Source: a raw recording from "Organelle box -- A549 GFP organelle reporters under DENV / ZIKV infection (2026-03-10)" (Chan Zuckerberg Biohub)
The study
Live human lung adenocarcinoma cells (A549), each well carrying one GFP-tagged organelle marker, were imaged in 3D every 6 h on a spinning-disk confocal, with Dengue virus, with Zika virus, or uninfected (two replicate wells). The collection allows one marker to be compared across these conditions.

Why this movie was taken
It is one of 16 Dengue fields with this marker, all from well C2; it was not chosen for what it shows. Left: GFP-tagged H2BC21, a marker for chromatin, as a maximum projection that may not span the cells' whole depth (gamma 0.7, fixed contrast; the brightest parts can saturate). Right: label-free phase of the same field, one plane, reconstructed from brightfield. Four frames, at 0, 6, 12 and 18 h after the first; 0.353 µm per pixel. Filming began a few hours after virus was added; the exact delay and the dose are not given. No channel reports which cells are infected. Cells can move, divide or detach unseen between frames. Bleaching, drift and focus are uncorrected. Fields of one well may overlap and are not independent replicates.

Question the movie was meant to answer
Do the number, shape, brightness or chromatin pattern of the nuclei, or the appearance of the cells in phase, change over 18 h in the Dengue well, and does any change differ from uninfected wells?

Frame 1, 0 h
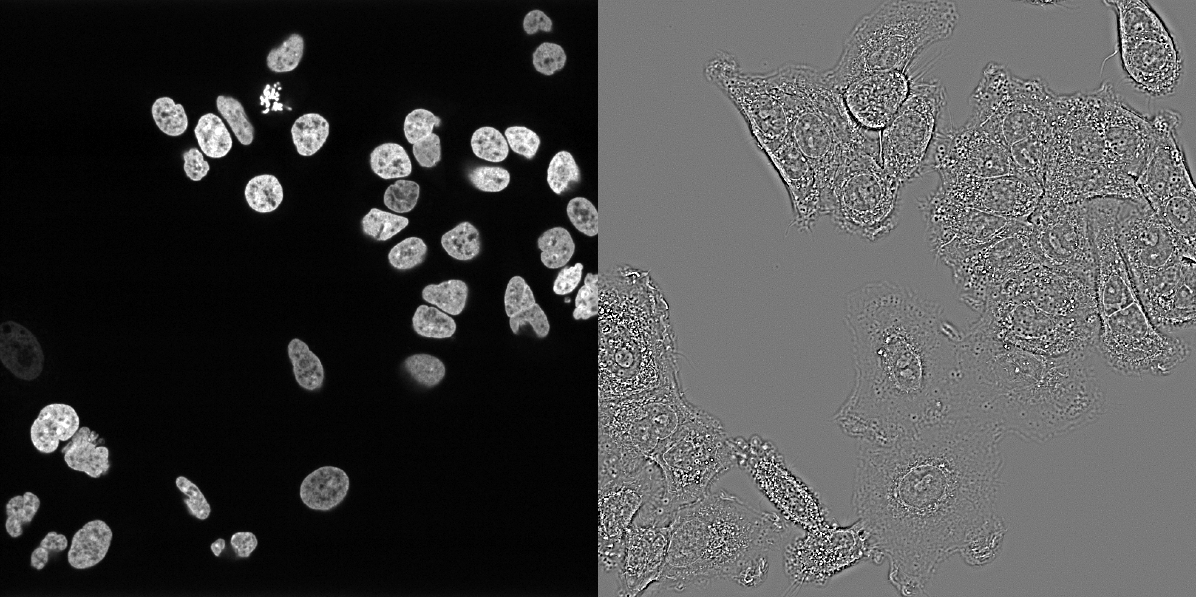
These A549 cells, an epithelial lung tumour line, carry GFP on histone H2B, which is built into nucleosomes, so the signal maps how DNA is packed. Dengue copies its RNA on remodelled ER membranes in the cytoplasm, so any effect on the nucleus may be indirect, through stress, interferon signalling, cell-cycle changes or apoptosis; in other work, viral capsid and NS5 also enter nuclei, and capsid can bind histones (PMC3164731, PMC8641875). The experiment asks whether chromatin or cell survival changes as infection proceeds.

For now the population looks alive and cycling. Most of the roughly 40 nuclei are in interphase, with finely textured chromatin, a few dense foci and dark holes where nucleoli largely exclude it. One cell in the upper island is probably in prometaphase: its chromatin is condensed into separate, very bright clumps inside a rounded but intact cell.

Several nuclei are lobed or notched. The most irregular, in the lower-left island, has a frayed border of small buds, and detached chromatin bodies lie beside two other nuclei, perhaps micronuclei or separated lobes. Such irregularities are common in aneuploid tumour lines, so they don't indicate infection. Most cells form spread islands with open space to grow into, but two granular, contracted cells with blebs at their edges bridge the lower island and a very flat cell. Their nuclei keep interphase texture, so they may be moving or respreading rather than dying. Which cells are infected is unknown.

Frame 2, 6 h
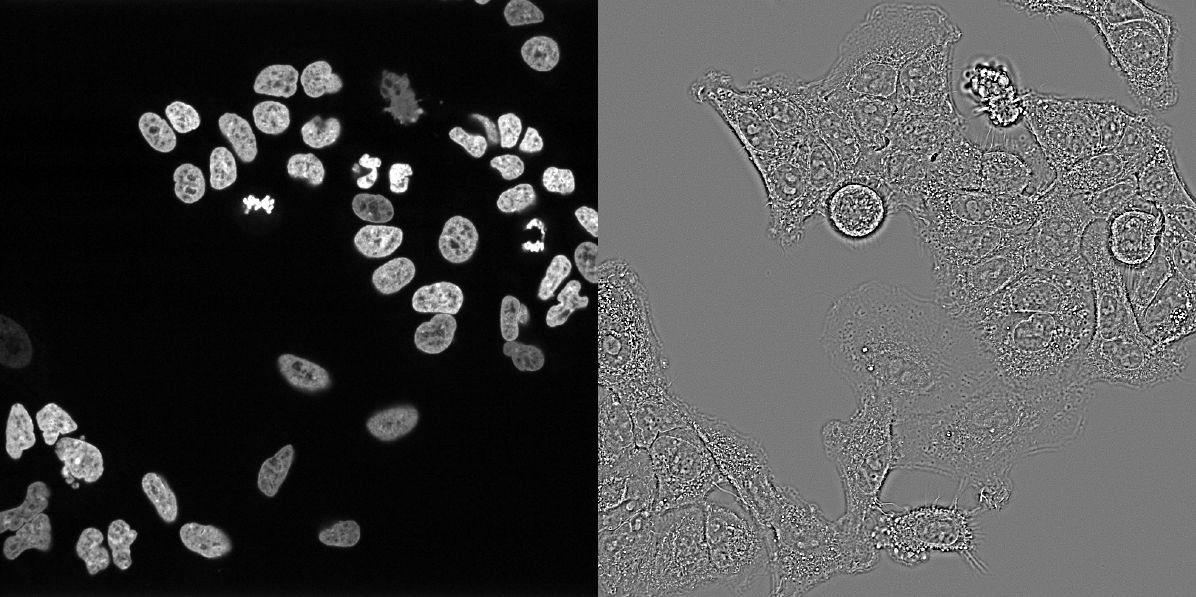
The population is proliferating strongly, so infection, wherever it is present, has not visibly stopped the cell cycle. Nuclei have risen from about 40 to nearly 50. A rounded cell at the island's edge holds its chromosomes in a compact, ragged plate, probably metaphase seen edge-on. A second rounded cell has two dense chromatin masses still joined along one side, probably early anaphase with trailing chromosome arms or a bridge. Two very bright, compact nuclei side by side are likely new daughters still decondensing, with a small fragment beside one.

Other divisions finished unseen. Two large nuclei in the lower island, one of them bilobed, have given way to pairs with matching H2B content. The very flat cell in the gap is probably now two: an elongated cell and a contracted, spiky one, whose nuclei together hold about as much H2B as the parent. The spiky cell is therefore more likely a daughter respreading than a cell dying. The two contracted cells seen before have probably spread, and the upper islands have merged.

In the lower-left island a nucleus carries a cluster of small chromatin bodies, probably the frayed nucleus seen earlier.

One cell is dying or dead: phase shows it shrunken and blebbed, and faint H2B fills a ragged body instead of a nucleus. Its nuclear envelope has probably failed, releasing histone. An uninfected well of this experiment also shows cells dying this way, so the death cannot be pinned on Dengue.

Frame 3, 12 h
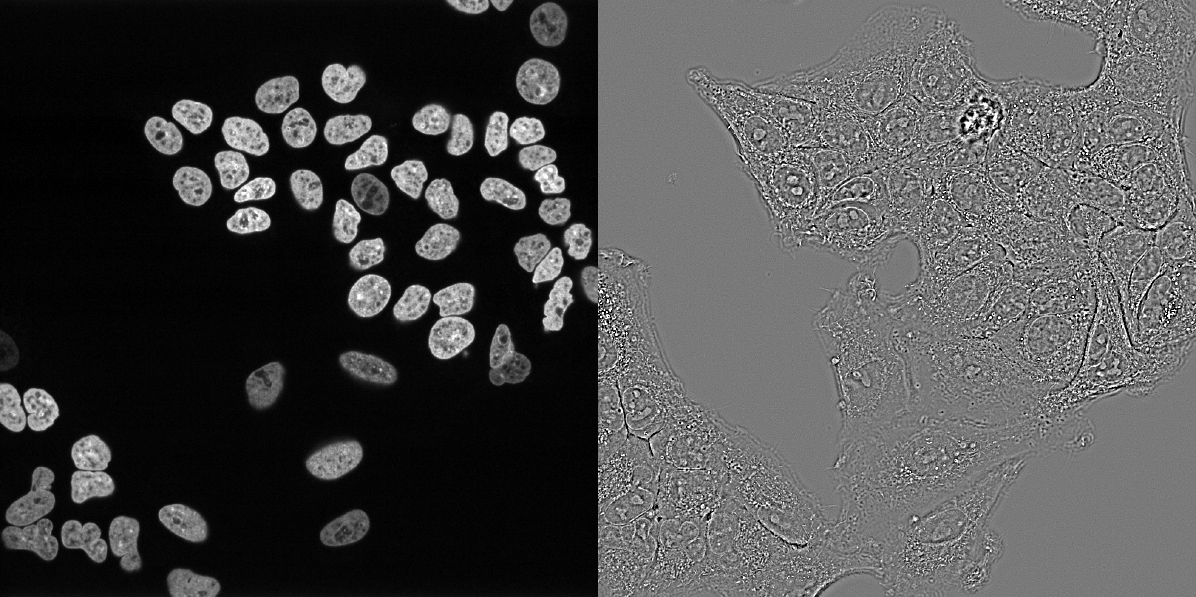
The divisions caught at 6 h appear to have finished, and the population remains mostly healthy. Where the metaphase plate lay, two adjacent, brighter nuclei now sit in flattened cells with interphase texture, so the chromosomes probably separated and decondensed as the daughters respread. The anaphase cell's daughters cannot be paired with confidence, because two touching nuclei near its place differ clearly in brightness and one resembles an older neighbour. No mitotic figure is visible now. Because mitosis lasts about an hour, an empty snapshot of some 50 cells can occur by chance and doesn't show viral arrest.

The lower-left nucleus that carried a cluster of small bodies has given way to two smooth, equal nuclei with a cell border between them, together holding about the H2B it held. It probably divided, and the small bodies may have rejoined the main chromosome mass; six hours hides the route. An irregular nucleus therefore did not commit this cell to death.

The dead cell persists in phase as a compact, blebbed remnant lying against the sheet, but its H2B signal has fallen almost to background, probably because histone leaked out or was degraded; a remnant above the projected depth is possible. The contracted, spiky cell has respread with its nucleus intact, as a new daughter would. Cells have spread over more of the open space, and the group at the upper right has joined the main island. No shared chromatin change suggests a Dengue effect.

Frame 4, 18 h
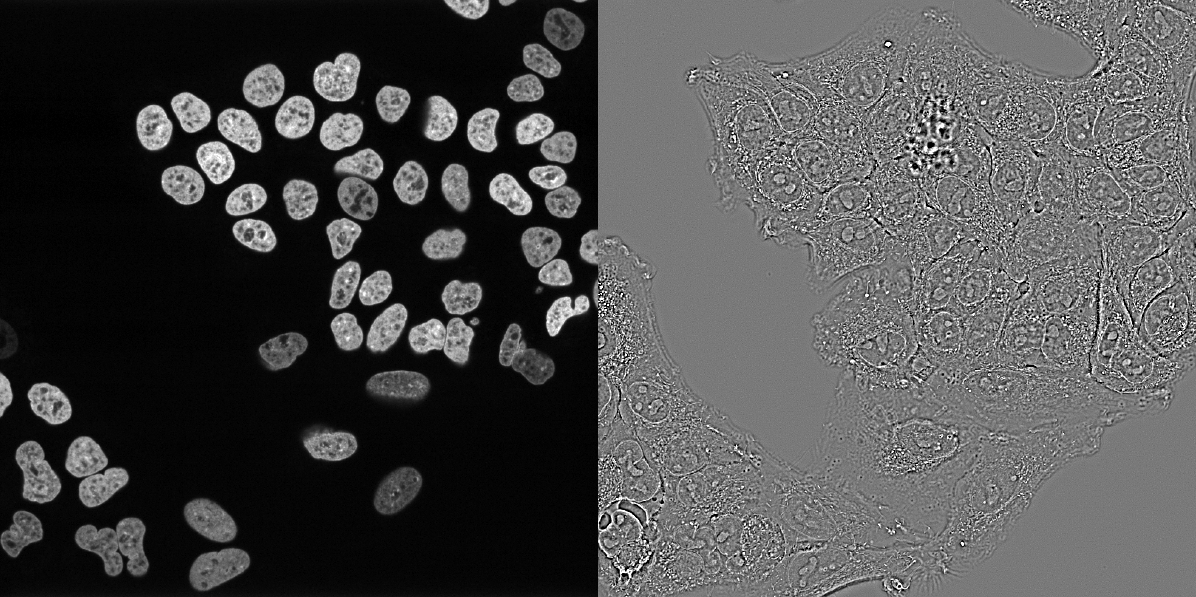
The population has kept dividing, which supports reading the lack of mitoses at 12 h as a gap in sampling rather than an arrest. Two large nuclei, one at the upper right and one low in the main island, have each given way to a pair of smaller ones; at the upper right, the pair holds about as much H2B as the parent did. A third, large and round, probably did the same, though its crowded neighbours blur the tracing. Such large nuclei were probably in G2, with replicated DNA. All the new nuclei already have interphase texture, and no mitotic figure is in view, so mitosis fell between frames. A small chromatin body beside the lower pair, near where a faint speck lay before, is probably a micronucleus.

A cell at the edge of the lower-left island has changed form: it is rounded within a sharp rim, with clear, crescent-shaped spaces around a lobed nucleus whose chromatin still looks like interphase. It may be vacuolating, pulling away from its neighbours or being enclosed by one; the H2B gives no sign of death.

The first dead cell's remnant has broken into scattered droplets over the sheet, still without H2B signal of its own. Living cells have filled a notch in the island's edge.

Over 18 h, nuclei show no shared condensation, fragmentation or loss. Their number rose about 1.5-fold, within the 1.4- to 1.7-fold range of three uninfected fields, so slowed growth is not evident here. Dengue may be acting without visible nuclear damage, or few cells may be infected.

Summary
A549 cells pack their DNA with histone H2B, so the tag follows chromosomes as they condense, separate and reopen into interphase chromatin. Dengue replicates in the cytoplasm, so it could reach this system through stress, interferon, cell-cycle or death pathways. At 0 h most nuclei were in interphase, with one probable prometaphase and one frayed nucleus; two contracted cells had probably spread by 6 h. At 6 h one cell was in probable metaphase, another in probable early anaphase, and two bright, compact nuclei were probably new daughters. Several other parents had been replaced by pairs, including a flat cell whose contracted daughter respread by 12 h; a separate cell was blebbed and dying. By 12 h the metaphase cell and a cell with several small chromatin bodies had each probably become two, and the dead cell's H2B had almost vanished. By 18 h at least two more large nuclei had given way to pairs, the corpse had dispersed into droplets, and one rounded cell showed clear crescent-shaped spaces. Nuclei in the field rose from roughly 40 to the high 50s, through division and perhaps entry at the edges, and cell cover grew from about 55% to 70%. Nearly all nuclei kept ordinary interphase texture.

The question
Partly answered. In this field nuclear number rises across all four frames, about 1.5-fold. Three uninfected fields, from two wells, rise 1.4- to 1.7-fold, and two other Dengue fields about 1.2- and 2-fold, so no consistent slowing shows. Lobed nuclei and small chromatin bodies occur with and without virus. Chromatin unevenness, the share of each nucleus taken by H2B-poor holes and the slight fall in brightness do not set this field apart from the uninfected ones. In phase, cells spread and islands merge; one cell clearly dies, by 6 h, and cells in an uninfected field die at the same time with the same histone leak. Contracted cells respread. The rounded cell at 18 h has a close match in another Dengue field and none in three uninfected fields at 18 h, too few to attribute to virus. Infected cells are unmarked, fields of one well are not independent, and there is only one Dengue well, so subtle chromatin changes, modest effects on growth or later death remain possible.

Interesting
1. A nucleus that is frayed at 0 h, and probably the one with several small bodies at 6 h, is replaced by two smooth nuclei by 12 h. Mitosis may have gathered stray chromatin back into the daughters; I'm moderately confident of the division, less of the rescue. Similar bodies occur in uninfected fields. Dengue protease can cleave cGAS (PMC10011430), but whether micronuclei drive cGAS signalling is disputed (PMC13561860). Test with minute-scale imaging plus lamin, centromere and cGAS markers and viral antigen, in infected and control wells.

2. At 18 h a rounded cell with clear crescent-shaped spaces keeps intact chromatin, here and in a second Dengue field, while two cells in an uninfected field fill with many round vacuoles instead. The crescents could be swollen ER or endosomes, retraction from neighbours, or one cell enclosing another; confidence in a viral link is low. Test with membrane, ER and lysosome markers and viral antigen, scoring many fields blind in replicate wells.

3. The dead cell loses H2B between 6 and 12 h, yet its remnant persists in phase and disperses over living cells by 18 h. An uninfected corpse fades more slowly but also leaves droplets, so this looks like general clearance. Neighbours may be extruding or engulfing it; I'm confident of the sequence, not the mechanism. Test with faster 3D imaging, a caspase reporter, a membrane-permeability dye and a pH-sensitive engulfment label.

